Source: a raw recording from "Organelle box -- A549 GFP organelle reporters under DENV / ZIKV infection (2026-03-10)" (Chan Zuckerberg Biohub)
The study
Live A549 human lung adenocarcinoma cells, each well carrying one GFP-tagged marker (NPM1, H2BC21, ACTB, SLC3A2 or G3BP1), were imaged in 3D every 6 hours on a spinning-disk confocal under four conditions: two uninfected replicate wells, Dengue virus and Zika virus.

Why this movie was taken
It is one field of uninfected control well A3, a comparison for the infected wells with the same marker (Dengue C3, Zika D3); the second control well is B3. Nobody chose it for what it shows, and it may be uneventful. Left: GFP-tagged ACTB, a marker for the actin cytoskeleton, as a maximum projection that may not span the cells' whole depth; gamma 0.7, fixed contrast, brightest parts can saturate. Right: label-free phase, one plane, reconstructed from brightfield. No channel reports infection, and the machine-predicted nucleus and membrane channels are not shown. Scale 0.353 µm per pixel. Only four frames, at 0, 6, 12 and 18 h after the first; filming began a few hours after virus was added to the infected wells. Cells can move, divide or detach unseen between frames. Bleaching, drift and focus are uncorrected. Fields of one well may overlap and are not independent replicates.

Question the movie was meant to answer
How do the GFP-ACTB signal, cell shape and cell number look over 18 h without virus, as a baseline for the infected wells?

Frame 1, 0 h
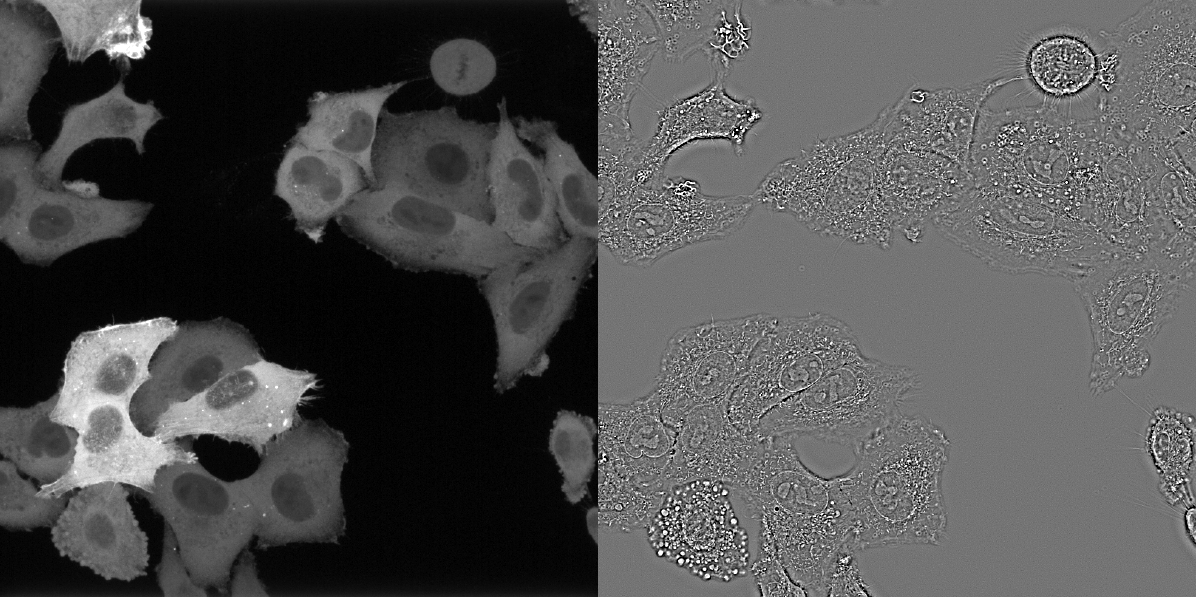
These A549 lung carcinoma cells build their shape from actin that cycles between soluble monomers and filaments: polymerisation pushes edges outward, while myosin pulls on bundles anchored to the substrate. GFP-ACTB reports both pools, so the even cytoplasmic glow is probably mostly unpolymerised actin, and the brighter rims, spikes and streaks are filaments. Dengue and Zika might alter this balance, adhesion or survival; this uninfected field shows what 18 h of culture does without them.

The cells are adherent, in subconfluent islands with open substrate to spread into. Phase also shows a few cells with almost no GFP-ACTB, one bridging the upper island to its neighbours, so not every dark gap is empty. Most cells are flat, with nuclei containing less actin than the cytoplasm. Three neighbours and a cell at the field's top edge carry far more GFP-ACTB, probably through unequal expression, and show filaments most clearly: edge bundles, spiky protrusions and fine stress fibres. The top-edge cell also bears an intense ruffle, with matching folds in phase. One of the three neighbours has thread-like signal over its nucleus, either intranuclear filaments or cortical actin projected onto it.

One cell is in mitosis, apparently at metaphase: it has rounded up to about 22 µm, its nuclear boundary is gone, and the chromosomes exclude actin as a dark central bar. Fine retraction fibres still tether it to the substrate. Another cell, in the lower island, is covered in refractile spheres. Those along its knobbly margin contain GFP-ACTB, so they are probably membrane blebs filled with cytoplasm, from stress or incomplete spreading.

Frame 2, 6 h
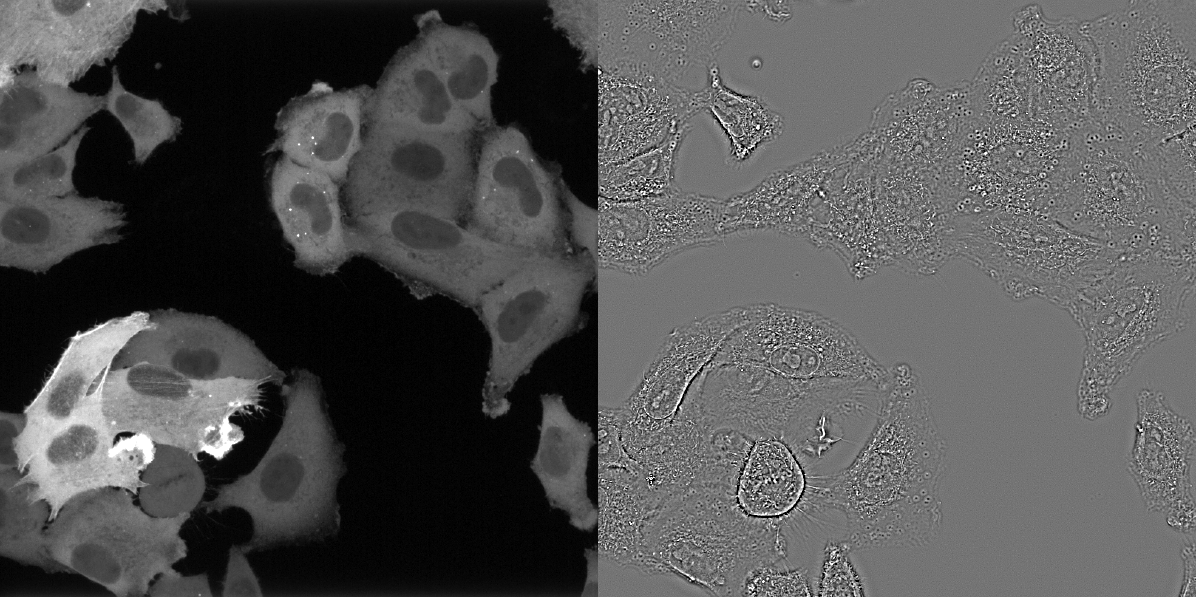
The population is still proliferating. Where the metaphase cell stood, two flat neighbouring cells now fill the upper edge of the island. They are probably its daughters, respread and reattached after a division that fell between frames. In the lower island another cell has rounded up with an actin-excluding bar, probably a metaphase plate. Its retraction fibres still reach the substrate, and its rounding probably helped widen the hole already present among its neighbours.

Two actin-rich cells have built intense, ragged crests along this gap, and phase shows relief at one of them. These are probably membrane ruffles, where branched actin assembly lifts the edge. The gap may have triggered them, but the order is unseen, and ruffling is not special to it: the top-edge cell carried a similar ruffle at 0 h and has since lost it from view. The threads over one nucleus are now parallel and run along its long axis, favouring a contractile actin cap over intranuclear filaments.

The knobbly cell appears to have flattened and lost its refractile spheres, if it is the same cell. That fits blebs being drawn back as a cell spreads, so my suggestion of stress looks weaker.

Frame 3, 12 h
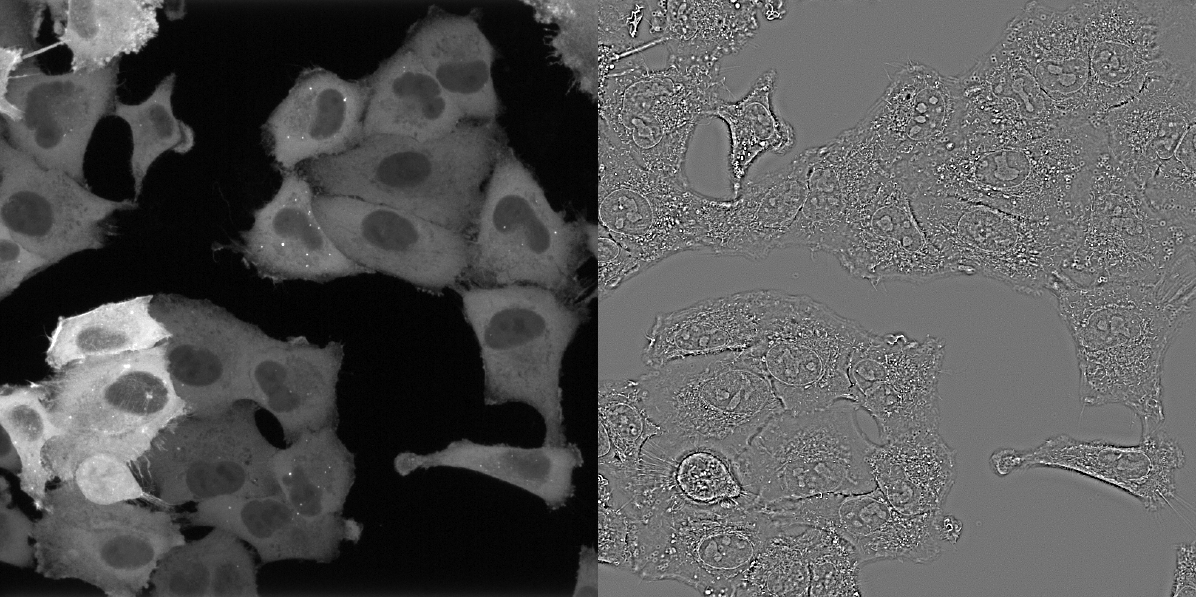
The lower island has closed most of its gap and become a more continuous sheet. Weakly labelled cells now fill the space around the former metaphase cell, which is no longer rounded; it probably divided and its daughters respread, though I cannot pick them out. Both intense ruffles along the gap are gone, fitting transient branched actin that disassembled, perhaps as neighbours made contact. Smaller ruffles now stand at free edges elsewhere, on the lower island's outer margin and on a spindly cell beside the upper left group.

An actin-rich cell has now rounded up, still tethered by a bundle of retraction fibres. Its smooth outline, without blebs, favours mitosis over death; no nuclear outline remains, but no clear chromosome plate shows its stage. Four strongly labelled cells occupy the cluster where three were obvious, through either division or arrival from outside.

The nuclear threads, if in the same cell, have changed from parallel cables to a finer array radiating from a bright focus over a rounder nucleus, suggesting a remodelled actin cap with less one-directional tension. Below the upper island, a cell probably seen at the field's edge at 6 h has elongated into open substrate with a blunt protruding tip. Its nucleus has moved about 11 µm the same way, so it is probably migrating.

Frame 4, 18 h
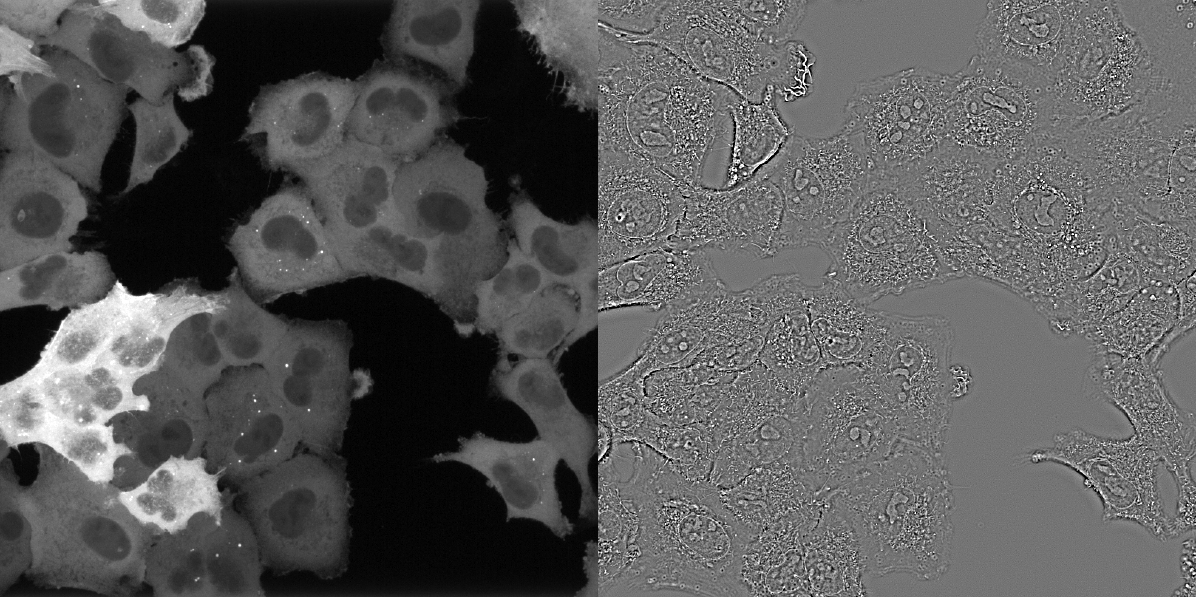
Growth and spreading are now knitting the islands together: a weakly labelled cell in the lower island reaches the upper island, and the hole inside the lower island has closed. The actin-rich cell that had rounded up is gone, and the strongly labelled cluster now holds about six cells rather than four, so mitosis with respreading is likely, though arrival from outside is possible. Several have lobed or multiple small nuclei. The same holds for weakly labelled cells: in each island, a cell with one smooth nucleus at 12 h appears replaced by two neighbours with lobed nuclei. These are probably recent daughters whose nuclei have not rounded out, or whose chromosomes missegregated, but no division was seen.

The actin-rich cells pack tightly and glow about 20% more strongly than at 12 h, while weakly labelled cells have not brightened. They are perhaps thicker, so GFP-ACTB brightness need not mean more polymerisation. No nucleus now carries the radiating threads, only speckles; the actin cap may have dispersed, or its cell may have divided. New ruffles with phase folds rise at two other free edges, so ruffling persists in this culture.

The elongated cell's tip has retracted about 14 µm and its body broadened, while its nucleus moved about 7 µm, mostly sideways, so its earlier extension did not become sustained crawling. Over 18 h, this field shows crowding, turnover and very unequal labelling without virus, but no widespread rounding or loss.

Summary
A549 cells spread, divide and hold together by cycling actin between soluble monomers and filaments, with anchored bundles resisting myosin pull. At 0 h, flat cells formed islands separated by substrate that was mostly open but partly occupied by cells with almost no GFP-ACTB, and one cell stood rounded at an apparent metaphase. By 6 h two flat cells occupied its place, probably its daughters. A second cell had rounded with a likely plate, while two actin-rich neighbours bore intense ruffles along a gap in the lower island. By 12 h those ruffles were gone, the gap had mostly closed, and an actin-rich cell had rounded without blebbing. By 18 h no such rounded cell remained, the strongly labelled cluster had grown from three cells to about six, pairs of cells with lobed nuclei had appeared in both islands, and the lower island reached the upper one. Over one nucleus, threads became parallel at 6 h, possibly radial at 12 h and were absent by 18 h, through cap remodelling or division of that cell. Divisions themselves, and the order of ruffling and gap closure, fell between frames.

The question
Partly answered. GFP-ACTB stayed mostly diffuse, with edge spikes in all frames and ruffles on one cell or another in all frames, strongest at 0 and 6 h. Typical weakly labelled cells kept nearly the same brightness (within about 10%), so bleaching was slight, while a few very bright cells gave roughly a third of the signal. Most cells remained flat and attached; the rounded ones at 0, 6 and 12 h look mitotic or probably so. Labelled cells rose by eye from about 27 at 0 h to about 39 at 18 h, and their cover from 44% to 66% of the field, through division, migration or both, with no widespread loss. Three other control fields, one from this well and two from the second, gained cover by a similar factor (about 1.6 to 1.7, against 1.5 here). The baseline is therefore growth and crowding, so rounding, ruffles, blebs or bright actin alone would not indicate infection. Few fields, four timepoints, saturation, unequal expression and cells without label prevent a quantitative baseline, and no infected comparison is made here.

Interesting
1. Bright GFP-ACTB puncta lie in many weakly labelled cells. In this field their density roughly doubled between 6 and 12 h and stayed high, but other control fields differed, one barely changing. They could be actin on endosomes, tagged-protein aggregates or lysosomal autofluorescence. Their presence is sure, but an increase as a general feature is not. Phalloidin, LysoTracker and untagged cells would separate these.

2. Lobed, paired or multiple small nuclei are frequent at 18 h in both strongly and weakly labelled cells, often in neighbouring pairs; indented or paired nuclei also occur at 0 h and in another control field. They could be nuclei not yet rounded out after recent mitosis, segregation errors or failed cytokinesis. Actin-GFP has been reported to affect cytokinesis (PMC4769141), but the weakly labelled cells argue against high expression as the sole cause. The shapes are clear, the cause a guess. Imaging every few minutes with a histone marker, comparing high, low and untagged expressors, would test it.

3. The strongly labelled cells stay clustered as they increase, suggesting that daughters inherit high expression. I am moderately sure; arrival from outside remains possible. Lineage tracking, or sorting high and low cells and regrowing them, would show whether expression is heritable.

